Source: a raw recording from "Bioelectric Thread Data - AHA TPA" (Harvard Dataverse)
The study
The authors make fibrin threads seeded with human iPSC-derived cardiomyocytes (WTC-GCaMP6f line), meant to carry excitation between pieces of heart tissue, and stitch them into an isolated, perfused healthy rat heart.

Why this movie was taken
It is one of repeated, non-independent trials on one heart that received three sutures in turn, collected to test delivery by suturing. Here suture 3 is in the left ventricle. Left: raw fluorescence (grey, inferred green camera). Right: dF/F, 0-27.3%, square-root scale, black-purple-orange-pale yellow, against a running 4 s baseline, lightly smoothed and damped in dim areas. The channel mixes GCaMP6f calcium (human cells only) with a weak rat di-4-ANEPPS voltage signal (1-2%, brighter on depolarisation). The trigger logged 33 stimuli, first at 0.07 s, then every 0.500 s; a stimulus does not imply a response. Electrode site is not recorded (probably the suture), nor is use of a contraction blocker. There are 546 frames of 30 ms (averaged from 1 ms), 0-16.38 s, the whole recording; only about 273 of the file's frames are distinct. About 33 µm per pixel before 3x enlargement. Motion is uncorrected, so flicker at edges and texture can be movement, and glow beside tissue can be scattered light.

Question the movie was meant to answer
During 2 Hz stimulation, does fluorescence change in the suture or the surrounding heart, where, and with what timing relative to the stimuli?

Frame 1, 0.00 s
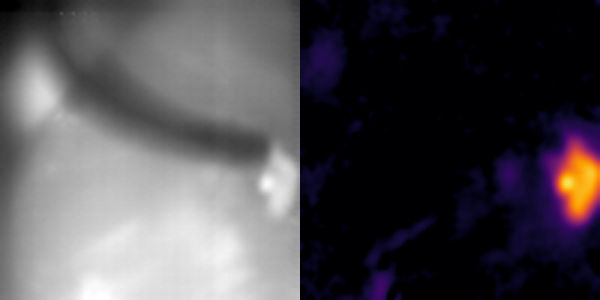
Two kinds of heart muscle share this field: the perfused rat left ventricle, and human iPSC-derived cardiomyocytes carried on a fibrin thread stitched into it. In both, an action potential opens L-type calcium channels and triggers calcium release that drives contraction. Only the human cells express GCaMP6f, which brightens as cytosolic calcium rises and dims over hundreds of milliseconds as calcium is pumped away. Rat excitation should appear only as a di-4-ANEPPS change of 1-2%. Pacing at 2 Hz asks whether either tissue follows each stimulus, and where.

The human cells already seem to be in a calcium transient. The compact bright patch at the field's edge, probably exposed suture, stands very roughly 15-20% above baseline, too much for the rat voltage dye and so most likely GCaMP6f. The first logged stimulus comes only at 0.07 s, so this rise probably reflects spontaneous beating or earlier pacing. A single frame cannot separate rise from decay.

A second bright patch, at the other end of the dark curved band (identity not given), barely departs from baseline, so raw brightness alone does not mark active cells. The ventricle shows only faint patches, which could be weak voltage signal, motion or scattered light, so its excitation is undetermined.

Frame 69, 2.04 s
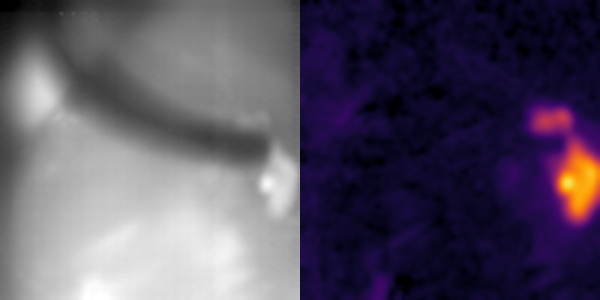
The human cardiomyocytes at the field edge answer some stimuli and skip others. The calcium transient present at the start is still decaying when the 0.07 s stimulus arrives; the upper end of the patch turns upward about 0.1 s later, and GCaMP6f peaks between 0.36 and 0.48 s. The 0.57 s stimulus evokes nothing, and calcium is at baseline by about 0.95 s. New transients then follow both the 1.07 and 1.57 s stimuli, the second with a slightly longer delay (about 0.13 against 0.09 s). Spontaneous beats could coincide, but three such delays favour capture with intermittent failure. In each beat the upper end leads, the lower band follows by about 0.06 s and the flank bulge by about 0.1 s or more, so the patch probably activates from its upper end.

With the third beat a separate small cluster lights beside the dark band's end, under a millimetre away, reaching about 7% near 1.92 s after staying silent in the first two. Its size and smooth rise and fall suit loosely coupled human cells better than motion.

The ventricle brightens broadly for one or two frames every 0.33 s, by under 1%, whether or not the suture fires. Edge streaks shift after each glow. A rat action potential followed by contraction, near 180 per minute, would do this.

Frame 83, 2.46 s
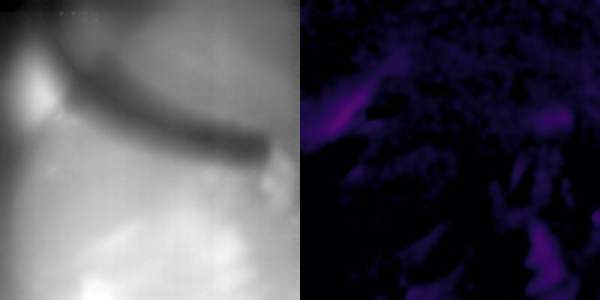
The human cardiomyocytes are relaxing from one calcium transient, most likely as SERCA and sodium-calcium exchange clear calcium from the cytosol. GCaMP6f in the main patch peaked near 1.9 s, takes about 0.2 s to halve from that peak and 0.1 s to halve again, and is at baseline by 2.46 s; the raw patch dims with it. Indicator unbinding also shapes this decay. The stimulus at about 2.07 s lands mid-decay, with the upper end already at half its peak, and raises no new transient, so the cells were either still refractory or not captured.

The small cluster dims over the same interval, so it shares this beat despite its earlier silence, which suggests intermittent rather than absent coupling. Its faint residue at 2.46 s may mean slower clearance, but the running baseline makes that uncertain.

The ventricle glows broadly for a frame or two near 2.16 s, on its 0.33 s rhythm, while the suture is only relaxing. Streaks along tissue edges strengthen near 2.10 s and again at 2.40-2.46 s, late in each cycle, so the wall is probably moving with the heart's own faster beat. Neither is evidence of propagation from the suture.

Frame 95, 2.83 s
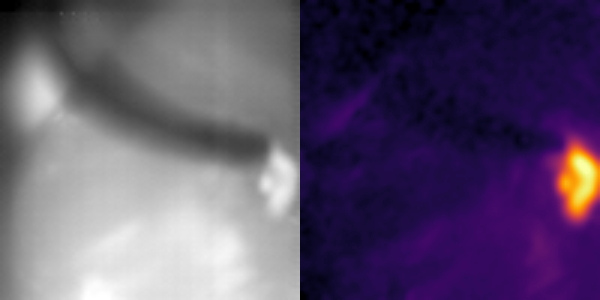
The human cardiomyocytes start a new calcium transient just after the stimulus at about 2.57 s. GCaMP6f is silent at 2.58 s, rises at the upper end of the patch by 2.64 s and along the whole band by 2.70 s. By 2.83 s the upper end has reached its peak, above 20%, while the lower band and flank bulge still climb. The timing fits capture, but a spontaneous beat could coincide. Calcium appears to spread about 0.7 mm in 60 ms, roughly 1 cm/s on the stated image scale. That is slow next to the 3.5-12 cm/s reported in human stem-cell-derived cardiomyocyte sheets [PMC5339708] and suggests sparse gap-junction coupling. The bulge lags the upper end by about 0.1 s, so the patch probably activates from its upper end, although uneven upstrokes could mimic this.

The separate cluster at the band's end does not join this beat, so its coupling to the main patch appears intermittent.

The ventricle brightens faintly and broadly in one step near 2.49 s, when the suture is silent, and again at 2.83 s, at a level plausible for di-4-ANEPPS. This continues its 0.33 s rhythm and could be a rat action potential, with motion contributing. The second glow coming about 0.2 s after the suture's onset does not establish transmission.

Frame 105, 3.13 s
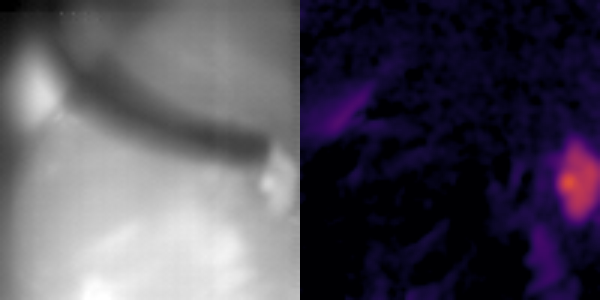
The human cardiomyocytes pass the peak of this calcium transient at about 2.83-2.89 s and then relax. GCaMP6f falls to about half its peak by roughly 3.04 s, and the raw patch dims with it. This matches the previous beat's decay, so clearance seems reproducible. The flank bulge is dimmer than the main band at 2.83 s, peaks near 2.92 s and stays brighter afterwards, which supports later activation there, though slower local calcium handling could contribute.

The stimulus at about 3.07 s arrives while calcium is still raised, and fluorescence keeps falling through 3.13 s. These cells may be refractory, but the last onset lagged its stimulus by about this long, so failure is not yet certain.

The ventricle's broad brightening is mostly gone by 2.89 s. That brevity suits a short rat action potential but also motion. Edge streaks return at 3.07-3.13 s while much of the wall dims, so contraction or movement is the likelier cause here; nothing visibly spreads from the suture.

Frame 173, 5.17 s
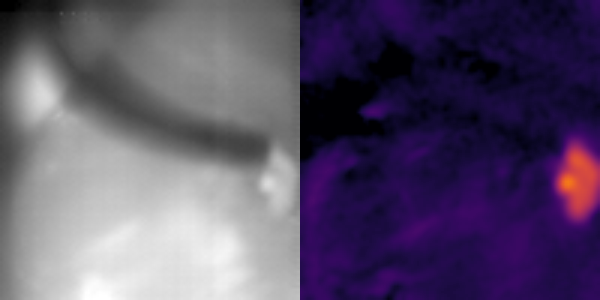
The human cardiomyocytes now follow two stimuli and miss the third, a 3:2 pattern. A new GCaMP6f transient is strong at 3.46 s, so the stimulus at 3.07 s, whose failure I left open, captured late. The next, at 3.57 s, finds the cells still in that transient and evokes no beat: calcium is almost at baseline by 3.82 s. After this pause the upper end alone lights at 4.15 s, 0.08 s after the 4.07 s stimulus, repeating the earlier onset site and delay. Another transient, after the 4.57 s stimulus, is near its peak at 4.84 s.

Onsets therefore alternate short and long intervals, which fits stimulus-locked activation better than regular spontaneous beating. Slow recovery of excitability, with increasing delay before each miss (Wenckebach-like), is a likely cause: the second beat of each pair starts about 0.01-0.02 s later at the upper end and about 0.05 s later at the flank bulge. The pattern is not rigid, because at 5.17 s, 0.1 s after the third stimulus in this run, the upper end is already turning upward while the rest of the patch still falls.

The ventricle's broad glow recurs as brief flashes every 0.33 s, through suture beats and pauses alike. That suits the heart's own beat rather than drift, with no visible transmission.

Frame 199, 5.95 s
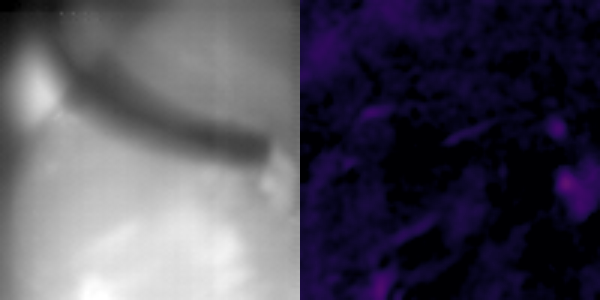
The human cardiomyocytes capture the stimulus at 5.07 s, giving three beats from three successive stimuli. At 5.17 s only the upper end is turning upward while the lower band and bulge still fall; by 5.29 s the new transient is strong, led by the upper end. Activation is later than in the first beat after the pause, by about 0.025 s at the upper end and 0.08 s at the flank bulge, as if each step along the patch meets less recovered cells. The bulge then stays brightest through the decay. The stimulus at 5.57 s evokes no beat: calcium falls to near baseline by 5.95 s.

This group is three beats from four stimuli, so the ratio varies. Variable Wenckebach-like block, with delay growing until a beat drops, fits best, but spontaneous beating with pauses is not excluded.

A tiny spot at the dark band's end lights to about 1% at 5.95 s while the main patch is nearly quiet. It is much weaker than the cluster's earlier transient, so it is probably motion. The ventricle glows at 5.17, 5.49 and 5.83 s, keeping its 0.33 s rhythm at changing delays from the stimuli. That fits the heart's own beat and shows no transmission.

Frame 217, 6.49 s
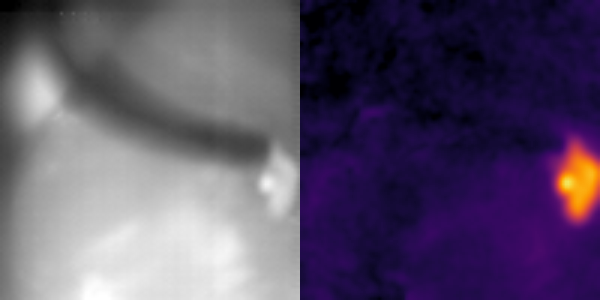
The human cardiomyocytes capture again after the dropped beat. GCaMP6f is near baseline at 6.04 s, confirming that the 5.57 s stimulus failed. The upper end then lights at 6.13 s, about 0.06 s after the 6.07 s stimulus, and the whole band is active by 6.22 s. Post-pause onsets near 2.6, 4.1 and 6.1 s share this short delay and are three or four stimuli apart, which strengthens stimulus locking over spontaneous beating. Rest probably lets sodium channels recover, giving a quick onset. Calcium climbs from baseline to near the top of the scale at 6.31-6.40 s, but this peak is no higher than in beats without a rest. The flank bulge again peaks later and outlasts the band.

The ventricle below the dark band glows faintly near 6.15 s, when the suture has barely begun to rise, and again at 6.49 s. These glows keep their 0.33 s spacing and drift against the stimuli, suggesting the heart's own beat, electrical or mechanical. Glow hugging the suture at 6.40 s could be scattered light; a normal ventricular wave would cross this field within about one frame, so the sequence does not show transmission.

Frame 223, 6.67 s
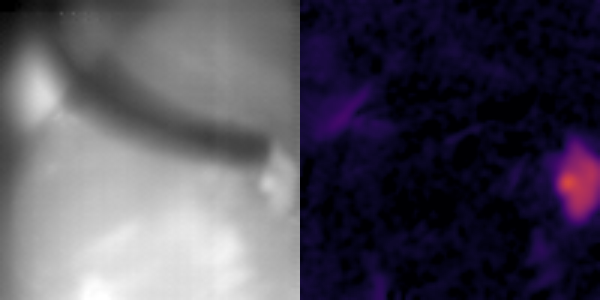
The human cardiomyocytes are relaxing from the post-pause transient, their calcium probably being returned to stores by SERCA and expelled by sodium-calcium exchange. GCaMP6f in the main patch falls smoothly and loses more than half its signal between 6.49 and 6.67 s. The flank bulge declines in parallel but stays brightest, as in earlier beats. The stimulus at 6.57 s lands mid-decay and brings no upturn by 6.67 s. After the 5.07 s stimulus the upper end was already turning upward at this delay, so failure now looks more likely than late capture, though only just. Incompletely recovered excitability would explain it.

The ventricle's broad glow largely fades within 30-60 ms, then thin streaks appear along tissue edges from 6.55 s and shift toward the far bright patch by 6.67 s. A brief rat action potential followed by contraction would give this order, though motion alone could too. The streaks begin before the 6.57 s stimulus, so it did not start them, and nothing visibly spreads from the suture.

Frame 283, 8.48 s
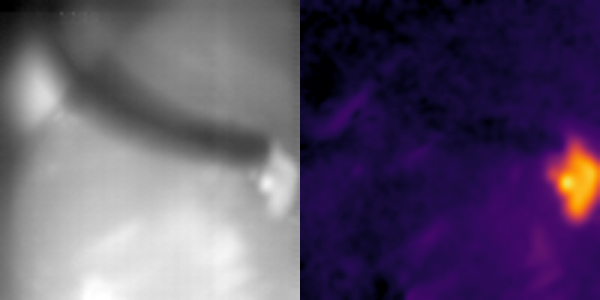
The human cardiomyocytes have slipped from Wenckebach-like dropping to answering every second stimulus, a 2:1 response. The 6.57 s stimulus failed: GCaMP6f is back to baseline by 6.97 s, when a captured beat would still be bright. The upper end leads again at 7.27 s, after the 7.07 s stimulus, with the flank bulge lagging and later brightest. By 7.87 s calcium is nearly cleared, so 7.57 s failed too. At 8.17 s, 0.10 s after the next stimulus, only the upper end is lit, and the full patch is bright by 8.48 s. Slower recovery of excitability could explain this, though a steady spontaneous rhythm near 1 Hz would look similar.

The ventricle's broad glow keeps recurring every 0.33 s, six times from 6.8 to 8.48 s. It comes near 7.80 s, with the suture almost dark, as well as at 8.48 s, with it bright, and it is absent between beats at 7.27 s although the suture is glowing. Scattered suture light is therefore unlikely. A rate near 180 per minute that continues through captured and missed stimuli fits the heart's own beat and shows no transmission.

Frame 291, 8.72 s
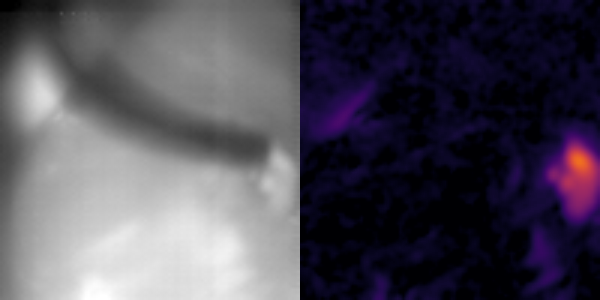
The human cardiomyocytes break out of the 2:1 pattern: their upper end starts a new calcium transient before the last one has cleared. GCaMP6f falls everywhere through 8.63 s, with the flank bulge again brightest. The upper end then stops dimming by 8.69 s and is clearly rising at 8.72 s, while the bulge and lower band keep relaxing. This is 0.12-0.15 s after the 8.57 s stimulus, a little later than the 0.10 s at which the previous beat showed a similar stage. Capture with slowed activation in partly recovered cells fits, and a steady 1 Hz rhythm, which I left open, now looks unlikely. The lower band has not yet joined, so full spread or local block are both possible.

The ventricle's glow is largely gone by 8.57 s, then edge streaks appear and end near the far bright patch, the same order as after 6.49 s. A repeated electromechanical beat of the heart is plausible, but motion alone could do this. Nothing visibly spreads from the suture.

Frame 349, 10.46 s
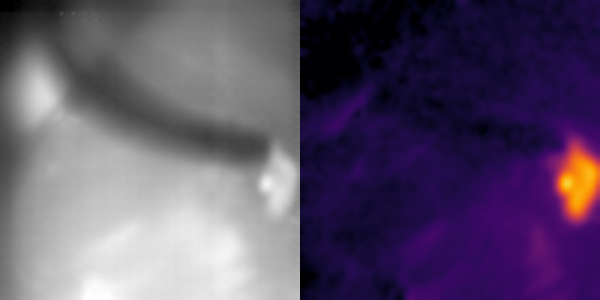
The human cardiomyocytes complete another Wenckebach-like group: three successive stimuli captured, then one dropped. The upper-end upstroke at 8.72 s did spread, since GCaMP6f is high across the patch by 9.02 s with the flank bulge brightest. At 9.29 s the upper end leads again while the bulge is comparatively dim, a new beat delayed after the 9.07 s stimulus. The 9.57 s stimulus fails, with only a residue at the bulge by 9.89 s. After this rest the upper end lights alone at 10.16 s, 0.09 s after its stimulus, and the patch is active at 10.46 s. Incomplete recovery of excitability probably lengthens the delay: the upper end starts about 0.04 s later in the second beat and no later in the third, but the bulge's delay grows a little further, from 0.19 to 0.27 to 0.28 s, before the drop.

The separate cluster beyond the dark band joins the second beat. It begins to rise near 8.75 s, just after the upper end, peaks at about 7% near 8.94 s, brightens in the raw image and fades through 9.59 s without joining the 9.29 s beat. This favours weakly coupled human cells over motion.

The ventricle's broad glow recurs every 0.33 s throughout, including 9.45 s with the suture bright and 10.11 s with it dark. Scattered light is therefore unlikely, and the glow looks like the heart's own beat, with no sign of transmission.

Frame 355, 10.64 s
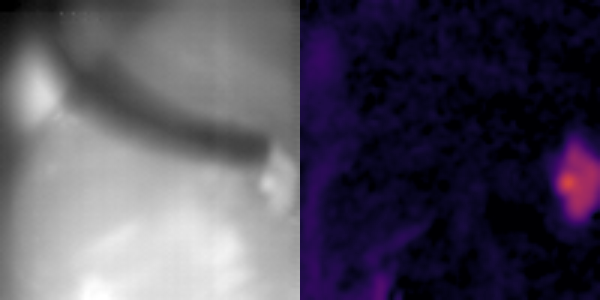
The human cardiomyocytes are clearing calcium from the post-pause beat, with no sign yet of another. GCaMP6f falls smoothly throughout the patch between 10.46 and 10.64 s, losing more than half its signal in the main band, and the raw patch dims too. The flank bulge declines in parallel but stays brightest, consistent with later activation or slower calcium clearance. The stimulus at about 10.57 s meets cells still relaxing, and the upper end shows no upturn 0.07 s later. After 8.57 s the upturn took 0.12-0.15 s, so capture remains possible.

The ventricle's broad glow drops sharply within 30 ms, while the suture has barely dimmed. That mismatch strengthens the case against scattered suture light. Streaks then appear along the wall's edge and in the lower tissue by about 10.58 s, repeating the earlier glow-then-streak order. The heart's own action potential followed by contraction would fit, but motion alone could still explain both. Nothing visibly spreads from the suture.

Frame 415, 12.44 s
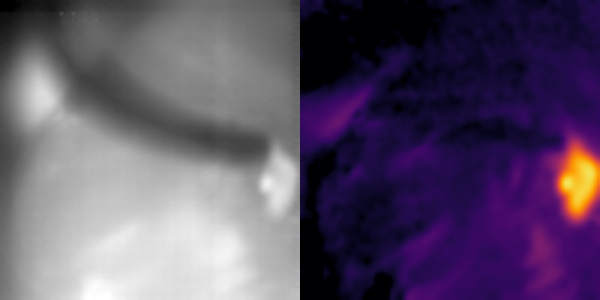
The human cardiomyocytes repeat the previous Wenckebach-like group: three stimuli captured, the fourth dropped. The 10.57 s stimulus, left open before, captured late, because GCaMP6f is strong throughout the patch at 10.94 s. At 11.24 s the upper end leads while the flank bulge is still dim, a delayed beat after the 11.07 s stimulus. The bulge is brightest by 11.54 s. The 11.57 s stimulus fails, leaving only a falling residue at 11.84 s. After the rest, the upper end alone lights at 12.14 s, 0.07 s after its stimulus, and the patch is bright by 12.44 s. Two matching 2 s groups strongly favour stimulus locking, with incomplete recovery probably setting the delay.

The ventricle glows broadly every 0.33 s through this group, including near 12.10 s, when the suture is dark, and 12.44 s, when it is bright. At 10.94 s the suture is bright but the wall is between glows. The glow is therefore neither scattered suture light nor a response to each suture beat or stimulus; it fits the heart's own beat near 180 per minute. Streaks at the far bright patch and wall texture grow from 11.84 s, so wall movement contributes between glows.

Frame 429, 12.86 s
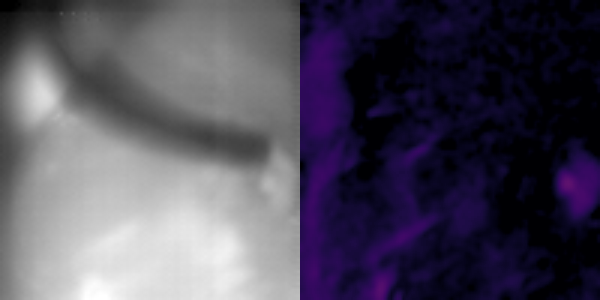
The human cardiomyocytes miss the second stimulus after a rest, so the repeating three-captured, one-dropped group breaks down. GCaMP6f falls from its 12.44 s high to roughly half by 12.6-12.65 s and is only a faint residue at 12.86 s. That is 0.29 s after the 12.57 s stimulus, beyond the delays of earlier late captures, and the upper end shows no upturn. As after 6.57 s, the stimulus probably met refractory cells, giving a 2:1 response here. The flank bulge again clears last.

The ventricle completes one beat in this interval. The broad glow of 12.44 s is mostly gone by 12.50 s; the heart's outer edge lights at 12.59 s; streaks return at the far bright patch and below the suture by 12.71 s; and a new broad glow follows near 12.75 s, 0.33 s after the last. The outer edge is bright again by 12.86 s. Glow, then outward edge shift, then recovery is the order expected of a rat action potential followed by contraction and relaxation, near 180 per minute. Nothing visibly spreads from the suture.

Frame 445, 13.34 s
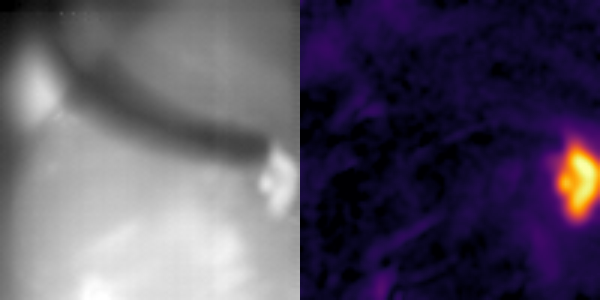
The human cardiomyocytes fire again after a full rest, confirming that the 12.57 s stimulus failed. GCaMP6f stays at or below baseline through 13.10 s. By 13.19 s, 0.12 s after the 13.07 s stimulus, the upper end is strongly lit with a weaker tail below. The whole band is active by 13.25 s, and the flank bulge joins by 13.34 s, still dimmer than the band near the top of the scale. Rest again yields a prompt onset, probably because excitability has recovered, but the calcium peak matches that of beats without a rest.

The ventricle's broad glow at 13.10 s appears while the suture is silent, so neither suture light nor this suture beat caused it. It comes 0.33 s after the previous glow. Its nearness to the 13.07 s stimulus is probably coincidence, because the same rhythm has been drifting slowly through the stimulus cycle, each third glow arriving about 7 ms earlier relative to the stimuli. This is the heart's own beat near 180 per minute, most likely rat voltage followed by contraction; transmission remains unsupported.

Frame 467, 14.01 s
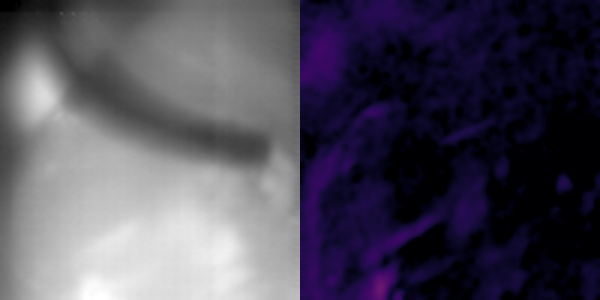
The human cardiomyocytes relax fully without another beat, so the 13.57 s stimulus failed and two successive stimulus pairs have now given 2:1 responses. GCaMP6f in the band falls smoothly, halving about 0.2 s after its peak and again 0.11 s later, and is at baseline by 14.01 s, 0.44 s after that stimulus. The upper end shows no upturn in this interval. The stimulus came when calcium there was still at about a third of its peak. The 8.57 s stimulus captured at a similar level, so residual calcium alone does not decide; the membrane was probably just short of recovery. The flank bulge peaks 0.06-0.09 s after the band, near 13.43 s, and leaves the last residue, repeating its late activation or slower clearance.

The ventricle glows broadly near 13.43 s and again near 13.77 s, on its 0.33 s rhythm, while the far bright patch darkens after the first. The second glow occurs while the human cells relax after the missed stimulus, so this suture beat probably did not drive it. The darkening suggests that wall motion accompanies the rat voltage signal.

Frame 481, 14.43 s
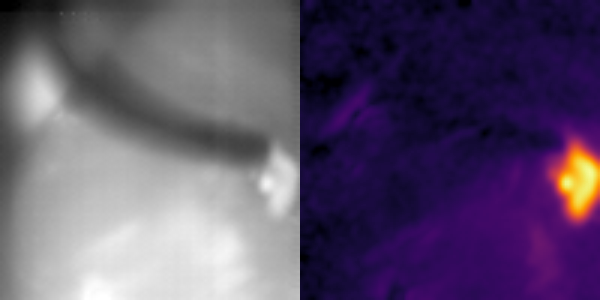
The human cardiomyocytes capture the 14.07 s stimulus after a full rest, making this the third consecutive beat driven by every second stimulus. GCaMP6f is silent at 14.07 s, rises at the upper end alone by 14.16 s, fills the band by 14.22 s and reaches the flank bulge weakly by 14.28 s. The repeated delay and order support stimulus locking, with the upper end activating first and passing excitation slowly downward. By 14.43 s the band has just passed its peak while the bulge matches it, again consistent with later activation there.

The ventricle glows broadly near 14.07 s, while the suture is silent, and again between 14.37 and 14.43 s, when the band is already dimming, so scattered suture light cannot explain it. The 0.33 s spacing continues the heart's own beat near 180 per minute. The weak change in wall texture at 14.16 s falls between the two glows and is probably the contraction following the first. The second glow's 0.27 s lag after the suture's onset is just where this independent rhythm falls and gives no evidence of transmission.

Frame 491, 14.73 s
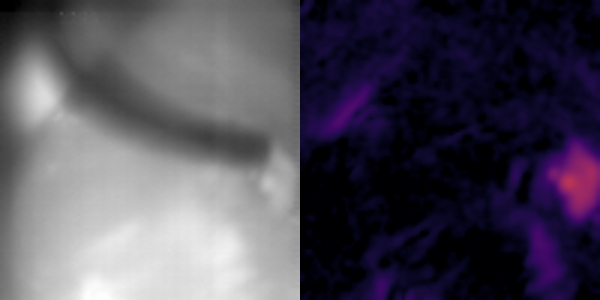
The human cardiomyocytes clear calcium from the captured 14.07 s beat without starting another. GCaMP6f falls smoothly along the band, reaching half about 0.2 s after its peak and halving again in 0.11 s, and the raw patch dims with it. The flank bulge outshines the band from 14.49 s, again fitting late activation or slower clearance. The 14.57 s stimulus arrives when calcium is still a third to a half of its peak. By 14.73 s, 0.16 s later, the upper end that normally leads shows no upturn and is among the dimmest parts, although earlier captures had turned upward by about 0.1 s. These cells are probably refractory, continuing the 2:1 response.

The ventricle loses its broad glow within about 60 ms. Streaks then shift to the heart's outer edge by 14.58 s, and by 14.73 s the 14.43 s pattern returns beside the far bright patch and below the suture, without the glow. The wall has thus contracted and recovered its position just before the next beat of its 0.33 s cycle is due. The glow is therefore not fixed by wall position alone, which favours rat voltage; nothing visibly spreads from the suture.

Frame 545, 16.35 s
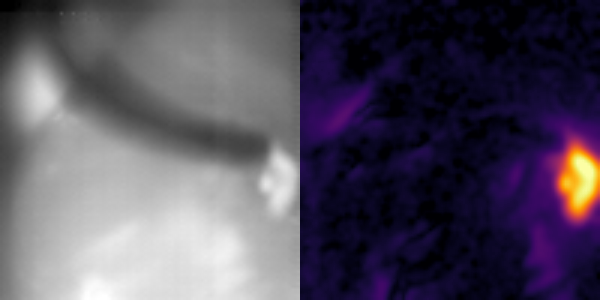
The human cardiomyocytes finish the recording still answering every second stimulus, extending the 2:1 run that began at 12.07 s to five beats. GCaMP6f is at baseline by 15.00 s, so the 14.57 s stimulus failed. At 15.27 s, after the 15.07 s stimulus, the upper end leads while the flank bulge is dim. The bulge is brightest by 15.54 s, and calcium keeps falling through 15.81 s, so 15.57 s failed too. The last stimulus, at 16.07 s, brings the band near the top of the scale by 16.35 s. Slow recovery of excitability probably sustains this 2:1 block. Beat size does not explain it, since these calcium peaks match those of beats that were followed by capture.

The ventricle glows broadly every 0.33 s to the end, including at 16.08 s while the suture is dark, so this suture beat did not cause that glow. The rhythm has neither gained an extra beat nor been reset by suture beats or stimuli, and its nearness to the 16.07 s stimulus reflects slow drift between two unequal rates. Motion follows each glow. The faint halo around the suture at 16.35 s is probably scattered light. Suture capture is well supported; transmission to the heart is not.

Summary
The human cardiomyocytes on the suture convert excitation into calcium transients, reported by GCaMP6f, and relax over roughly 0.4 s or more. They were already active at 0.00 s, before the first logged stimulus. The flank bulge was brightest then, the pattern later seen late in a beat, so that beat probably began earlier.

Under 2 Hz stimulation they beat on 21 of 33 stimuli. Until about 12 s they mostly caught two or three in succession and dropped one, with a 2:1 stretch from 6.07 to 8.07 s. After a dropped beat the upper end rose fastest 0.08-0.09 s after the next stimulus. Beats caught before full relaxation, as at 8.72 s, started later (0.10-0.13 s) and spread more slowly to the flank bulge. From 12.07 s they answered every second stimulus to the end. Calcium peaks were alike in both patterns. Incomplete recovery of excitability is the likely cause.

The rat ventricle kept its own beat throughout: a brief broad glow every 0.33 s (about 181 per minute), followed by edge streaks of wall movement.

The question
The movie answers this in large part. For the suture the answer is clear: its human cells change fluorescence repeatedly, in step with many but not all stimuli. Onsets at 2.64, 4.15, 6.13, 14.16 s and the delayed upstroke at 8.72 s show the locking; 12.86 s shows a missed stimulus. Because the electrode site is unknown, the excitation route is not established.

The heart also changes, but not in response to the stimuli. Its glow (5.17, 8.48, 12.44 s) is 0.4-1.3%, rises within a frame or so, precedes movement and is probably mainly rat action potentials. It appears at 13.10 and 16.08 s while the suture is dark, and drifts about 7 ms per second against the stimuli. Much the same rate is seen in this heart unpaced and at 1.5 Hz. Forty-nine beats pass with none added or visibly reset, so the suture shows no capture of the ventricle. Weak local coupling, or spread within a 30 ms frame, is not excluded.

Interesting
1. The human cells shift from Wenckebach-like dropping to sustained 2:1 block. A second 2 Hz trial also shows both patterns but returns from 2:1 to 3:2, so steady decline is not required. Slow sodium-channel recovery, long action potentials or varying electrode contact could cause this. I am confident of the pattern, not the mechanism. Varying pacing rate and strength while recording human-cell voltage would separate these.

2. The upper end leads every beat, excitation appears to spread at only about 1 cm/s, and the flank bulge peaks and clears last. The delay to the bulge grows from about 0.1 s after rest to about 0.15 s before a drop. Sparse gap junctions or slow local calcium handling could explain this. The order is reliable; the speed is rough and depends on the image scale. The original 1 ms frames, connexin-43 staining and moving the electrode would test it.

3. A separate cluster makes a full 7% transient on just two suture beats, peaking near 1.92 and 8.94 s, each just after the upper end's latest onsets. A similar single event occurs in the 1.5 Hz trial. It probably holds human cells with intermittent coupling; its size and smooth time course make motion unlikely. Human-specific staining and 1 ms frames around those beats would tell.

